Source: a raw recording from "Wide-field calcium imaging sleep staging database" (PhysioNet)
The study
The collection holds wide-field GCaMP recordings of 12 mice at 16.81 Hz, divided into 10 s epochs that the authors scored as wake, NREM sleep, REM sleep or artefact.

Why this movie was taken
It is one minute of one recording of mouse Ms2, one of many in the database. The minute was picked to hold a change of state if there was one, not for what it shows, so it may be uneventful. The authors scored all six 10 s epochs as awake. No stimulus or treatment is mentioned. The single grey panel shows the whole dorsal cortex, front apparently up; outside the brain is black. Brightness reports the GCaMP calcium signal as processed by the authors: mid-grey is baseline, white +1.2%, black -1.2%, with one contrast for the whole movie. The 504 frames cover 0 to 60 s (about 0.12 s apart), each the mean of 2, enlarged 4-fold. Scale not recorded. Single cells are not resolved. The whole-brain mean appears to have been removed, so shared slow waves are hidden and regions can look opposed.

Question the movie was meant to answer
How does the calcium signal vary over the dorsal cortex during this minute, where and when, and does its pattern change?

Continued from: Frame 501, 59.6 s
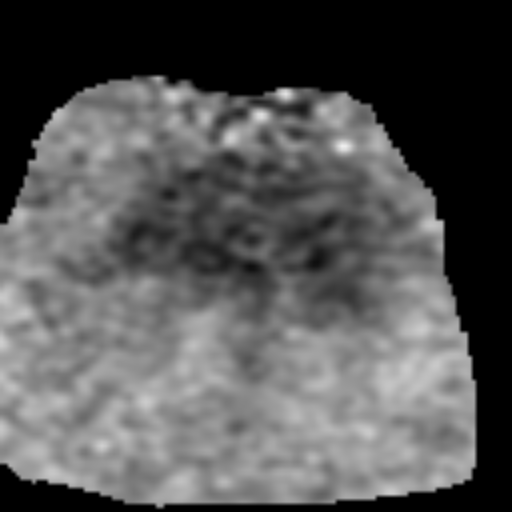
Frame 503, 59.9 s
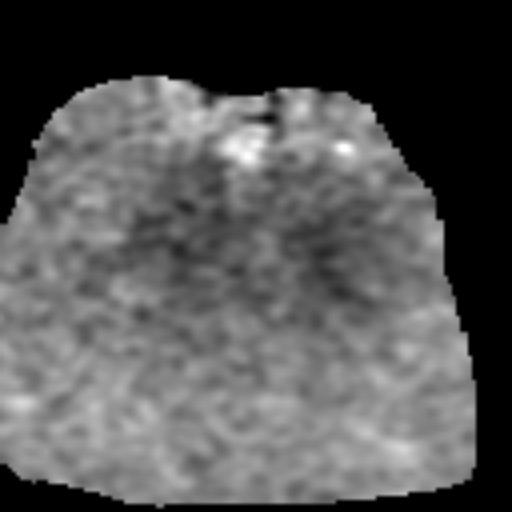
The sensorimotor cortex is still in its trough when the minute ends, after a brief partial lift. By 59.8 s the low weakens across frontal and medial motor areas. By 59.9 s it looks like two roughly paired lows, mainly in somatosensory cortex and clearer on the fixed spot's side, while the parietal rise has flattened. But by the last frame, a tenth of a second later, motor and somatosensory cortex is again about 0.5% below the mean on both sides, as deep as at 59.6 s. Excitatory drive has therefore probably not returned. A lift and relapse this quick resembles the fluctuation of the 27.4–28.5 s trough, and pulsation, slight motion or fast regional activity could produce it. The low stays in place meanwhile, so no backward passage has begun.

The frontal midline patch saturates within 0.3 s beside a sharp dark edge, suggesting a vessel or slight displacement rather than firing.

Over the minute, the awake cortex has alternated between frontal-sensorimotor and posterior activity, often with paired hemispheres but with several one-sided episodes, interrupted by two probable movement episodes, without a lasting change of pattern.

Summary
The dorsal cortex is a set of areas coupled by callosal and corticocortical fibres and by shared thalamic and neuromodulatory input. GCaMP reports their pooled calcium, here relative to the brain-wide mean. In this awake mouse the balance kept shifting between frontal-sensorimotor and parietal-visual cortex, often with the hemispheres paired. Sensorimotor or frontal-motor troughs appeared at 0, 5.0, 27.4–28.5, 36.6–37.8 and 59.6–60.0 s. Bilateral rises appeared at 1.6, 31.4, 43.3 and 48.4–49.3 s. The longest episode ran from about 9–10 to 17 s: sensorimotor cortex was raised opposite the leading side, joined by the other hemisphere near 14.5 s, while leading-side visual cortex stayed about 0.5% low. Other activity was one-sided, all in the leading hemisphere: posterior cortex at 2.5–4.3 s, somatosensory cortex at 34.5 and 54.0–54.4 s and, at first, visual cortex at 36.5 s. Sharp, unpaired changes at 8.5–10.0 s and 45.0–47.2 s probably reflect brain displacement or blood volume. The movie ended with the sensorimotor trough still deep.

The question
The movie answers this partly. Regional calcium varies mainly along the front-to-back axis, mostly over half a second to several seconds. Paired sensorimotor lows at 0.0 and 59.6 s contrast with raised frontal-motor and low parietal cortex at 48.2 s; at 28.9 s the lows lie farther back. The pattern changes repeatedly but returns to similar arrangements, without a lasting switch. That fits the all-wake scoring but does not confirm it, because the same axis dominates other minutes of this mouse that include sleep. The same opposition also flickers within tenths of a second, as at 27.3–27.4 and 59.9–60.0 s, so single frames are weak evidence of a change. The 10.0 s frame shows where probable motion mixes with firing. Mean removal hides shared waves and exaggerates opposition, so the movie cannot show absolute activity or identify what drives the swings.

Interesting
1. Quiet moved from sensorimotor toward parietal cortex most clearly at 37.3–39.0 s, in both hemispheres, and less so at 0–1.0 and 27.9–29.0 s, mainly opposite the leading side. Over the minute, anterior areas tended to lead posterior ones in four of six tested pairs (p = 0.007–0.03 against randomised phases, uncorrected), whereas neither hemisphere led consistently. The passage is about ten times slower or more than anaesthetised delta waves (PMC5648115). It could be a travelling wave or areas changing in turn. Confidence is moderate in the sequence, low in propagation. Restore the mean and repeat over many minutes; silencing an intermediate area would test corticocortical spread.

2. Pairing sometimes failed strongly: sensorimotor cortex opposite the leading side at 10.0–14 s, and leading-side somatosensory cortex at 34.5 and 54.0–54.4 s, where the matching area rose about a quarter as much or less. Local sensory input, one-sided movement or weaker callosal coupling could explain this. Confidence is good that the smooth patches at 34.5 and 54.4 s were one-sided, lower during the motion at 10.0 s. Film limbs, whiskers and eyes, map areas with stimuli, and silence callosal input.

3. Sustained frontal-sensorimotor rises accompanied or followed both probable movement episodes: from 10.0 to 17 s, one-sided at first, and at 48.4–49.3 s, bilaterally. They could reflect arousal or movement-related drive, as small body movements activate motor cortex in other awake mice (PMC8802326), but weaker rises occurred elsewhere and slow blood-volume change may contribute, so confidence is low. Align many episodes to movement and pupil size, with GFP and reflectance controls.

